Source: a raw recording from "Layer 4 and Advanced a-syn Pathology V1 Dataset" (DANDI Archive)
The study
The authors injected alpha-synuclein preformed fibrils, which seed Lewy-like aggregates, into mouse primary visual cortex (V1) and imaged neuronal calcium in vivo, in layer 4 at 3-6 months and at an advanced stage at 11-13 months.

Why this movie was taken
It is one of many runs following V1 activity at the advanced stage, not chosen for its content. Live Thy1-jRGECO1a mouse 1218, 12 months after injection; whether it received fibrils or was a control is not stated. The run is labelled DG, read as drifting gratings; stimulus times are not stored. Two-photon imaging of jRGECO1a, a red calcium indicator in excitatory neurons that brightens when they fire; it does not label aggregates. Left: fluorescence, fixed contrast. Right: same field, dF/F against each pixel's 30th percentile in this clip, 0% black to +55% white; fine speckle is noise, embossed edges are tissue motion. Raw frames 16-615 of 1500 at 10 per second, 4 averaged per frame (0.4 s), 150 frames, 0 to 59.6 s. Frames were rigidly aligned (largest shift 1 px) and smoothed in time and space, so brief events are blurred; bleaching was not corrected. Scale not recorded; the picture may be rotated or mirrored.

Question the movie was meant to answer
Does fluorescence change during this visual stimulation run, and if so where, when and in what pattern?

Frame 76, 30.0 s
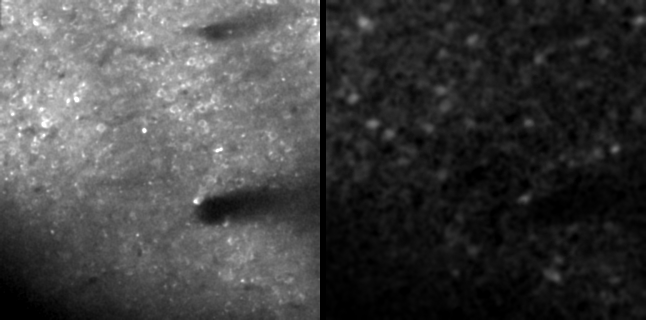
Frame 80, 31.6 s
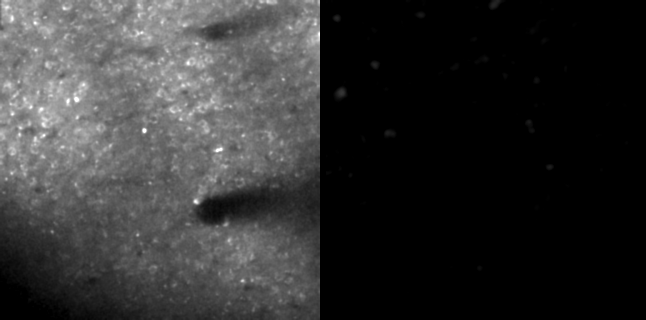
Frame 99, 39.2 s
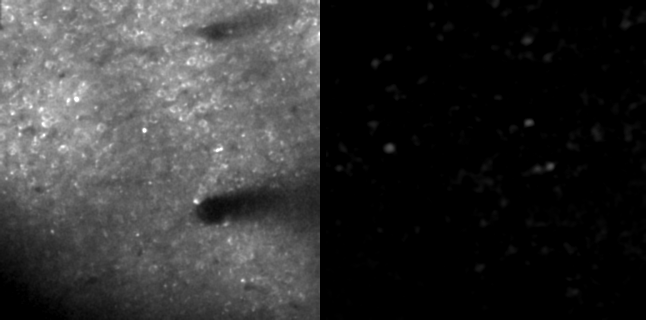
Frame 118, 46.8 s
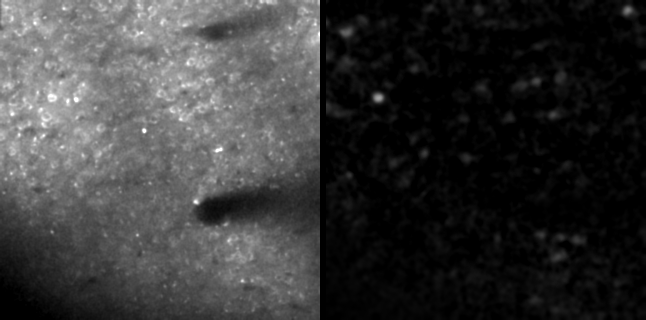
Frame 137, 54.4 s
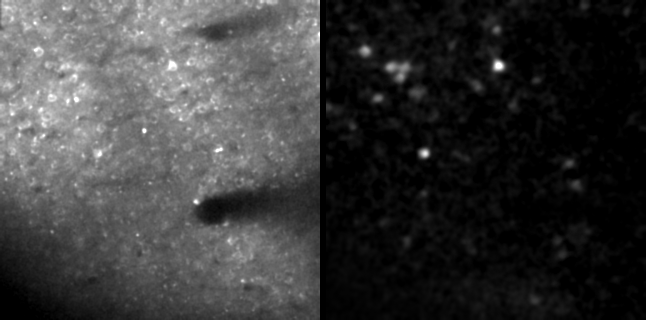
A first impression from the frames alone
Neurons tend to join runs of successive pulses and then drop out, as if excitability waxes for several seconds. Frames: an upper-left soma is lit at 23.6 and 26.4-27.6 s. A soma above the lower vessel is lit at 23.6 and 27.2 s, then again at 35.6 and 38.8-39.2 s. Another upper-left soma is lit at 40.4, 43.2 and 46 s. A left-of-centre soma and the tight cluster are lit at both 54.4 and 57.6 s. Repeats often fall about 3-4 s apart, near the spacing of the shared pulses, with long silences between runs. Inference: independent recruitment on each pulse would scatter the repeats, whereas runs suggest slow changes in excitability, short-lived ensembles, or the same grating shown in blocks. Cells were picked by eye because they repeat, so selection bias is serious, and some were active earlier as well.

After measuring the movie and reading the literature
Repeat firing is real, but runs are unproven
Some mouse visual-cortex neurons did light up two or three times a few seconds apart, but over the whole clip this was not reliably commoner than chance and none of five other movies repeated it, while a minority of cells in four of five visual-stimulation movies kept time with a regular 4-second rhythm that is probably the display.

The first reader saw neurons that seemed to join several pulses and then fall silent, and proposed that excitability waxes for seconds. The test that would settle this, comparing repeats across identical gratings, cannot be run: stimulus times, grating identity and behaviour are missing.

The test the reader proposed came out against the claim. Over 17 pulses and 150 bright-event ROIs, consecutive participation occurred 63 times against 55-58 expected (p about 0.2), although the test detects ten injected run cells. Slot-to-slot similarity on a 4-s cycle was also null (p 0.20). None of five other movies showed a consistent excess.

What is seen: four of five named cells or groups show their quoted repeats, most convincingly an upper-left soma at 40.4, 43.2 and 46.0 s (z 8-11) and a left-of-centre cell at 54.4 and 57.2 s; the cluster's second event was below threshold. Several fired outside these runs. The upper-left soma remains in focus.

There is a residual. In the reader's window, intervals near 4 s are in excess (22 vs 12.7, p 0.002; 12 vs 7.3, p 0.023), even without the named ROIs, but not earlier in the clip. The pairs come from 11-18 of 150 cells, and the excess is also present in cells weakly tied to any clock. It was tested because it looked this way, and over the whole clip its significance depends on the baseline (p 0.037 or 0.49).

A second pattern accounts for part of the spacing. Mean cell power peaks at 4.0 s in four of five visual-stimulation movies, not in the spontaneous one. Individually, only 8, 13, 13 and 17 of 150 cells are locked, against 0-3 at control periods. Three movies from two mice share phase in recording time but not in clip time, which argues against a codec or averaging artefact. I infer a 4-s stimulus cycle. Two of five named ROIs follow it; three do not. It therefore does not explain cell C or the residual excess.

The most economical reading is ordinary sparse V1 activity, partly stimulus-paced and selected by eye (about 55%). Arousal, short ensembles, similar gratings on neighbouring cycles, or true slow excitability remain open for the residual.

Tuned responses with this indicator and V1 ensembles that recur with stimulus orientation are published. No source paper was found, treatment is unknown, and nothing here bears on synuclein.

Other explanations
1. Slow change in each cell's excitability (about 8%). For: cell C; the frame 60+ excess, spread over 18 cells and several start times and not confined to locked cells. Against: whole-clip pulse matrix; 4-s slot similarity at lag 1 (0.023, p 0.20); 0 of 5 other movies. Decisive test, not runnable: full recording with grating identity.
2. Similar gratings on consecutive cycles (about 15%, within the best explanation). For: 1235 shows enrichment at 20 and 32 s with phase preserved (26 vs 15.3, p 0.003; 23 vs 12.0, p 0.002), as if stimuli recur. Against: no 4-s enrichment there (17 vs 25.2), and no common order across movies. Order in this movie unknown.
3. Arousal, running or short-lived ensembles gating cells in part of the clip (about 15%). For: excess confined to frame 60+; split halves of cells agree on slot similarity (r 0.42 vs 0.00 +/- 0.11), though that test had a flawed baseline. Behaviour not recorded here.
4. Chance plus selection by eye (about 45%, overlaps the best explanation). 55-58 consecutive pairs expected by chance.
5. Processing: see tried_and_rejected. Could make a marginal excess; unlikely to make the z 8-11 events.

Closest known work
Nearest, PMC11015011 (opened): awake mouse V1, 2-s gratings in 8 random directions with 1-5 s blanks; ensembles recur with orientation and some neurons prefer interstimulus periods. Same: sparse V1 groups recurring at stimulus times. Differs: GCaMP6s, known stimuli, no synuclein; no pulse-to-pulse run test in the passages read. Left as new here: only an unreplicated run excess in one clip, and recovery of a likely stimulus clock, which is not biology.
PMC6181368 (opened in passages): Thy1-jRGECO1a V1 cells give tuned grating responses; half-decay 110-180 ms. Same indicator; anesthetized.
PMC4534383 (opened in passages): shared trial-to-trial gain and offset changes in visual cortex; a lead for rival 3, passages read do not address runs.
PMC8643497 (opened in passages): synuclein fibrils, somatosensory cortex, raised activity and whisking-associated synchrony; no visual stimuli.
PMC9197391, PMC8376248 (not opened, abstracts): excitability in V1 ensembles in slices; ensembles over weeks.

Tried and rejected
Could processing have made it? 0.4-s averaging plus 1-2-1 smoothing blurs events to about 1 s and merges closer ones, but cannot create repeats 3-4 s apart; published half-decay is 110-180 ms. ROIs were chosen for bright events, which favours active cells. The excerpt is 60 of 150 s and the tested window was chosen post hoc: both can produce a marginal excess. Field brightness falls 1.31-fold; baseline choice moves the whole-clip p from 0.037 to 0.49.
Rejected tests: a slot test with a baseline shared by neighbouring slots gave lag-1 similarity (p<0.001) but also in the spontaneous control (p 0.001), so it was replaced. A check's 16-s median baseline depresses 4-8 s lags, so it is not used against runs. A check used one phase for all cells (lag 1 p 0.17). Two phase groups seemed visible in the main movie's top 40 cells, but among its 8 significant cells the split is not significant (p 0.17); it is in 8588 (0.001), 1161 (0.002) and 1235 (p<0.001). A check's null did not remove same-cell collisions, so its expectations may be slightly off. A check gave no output and was rerun as a check.

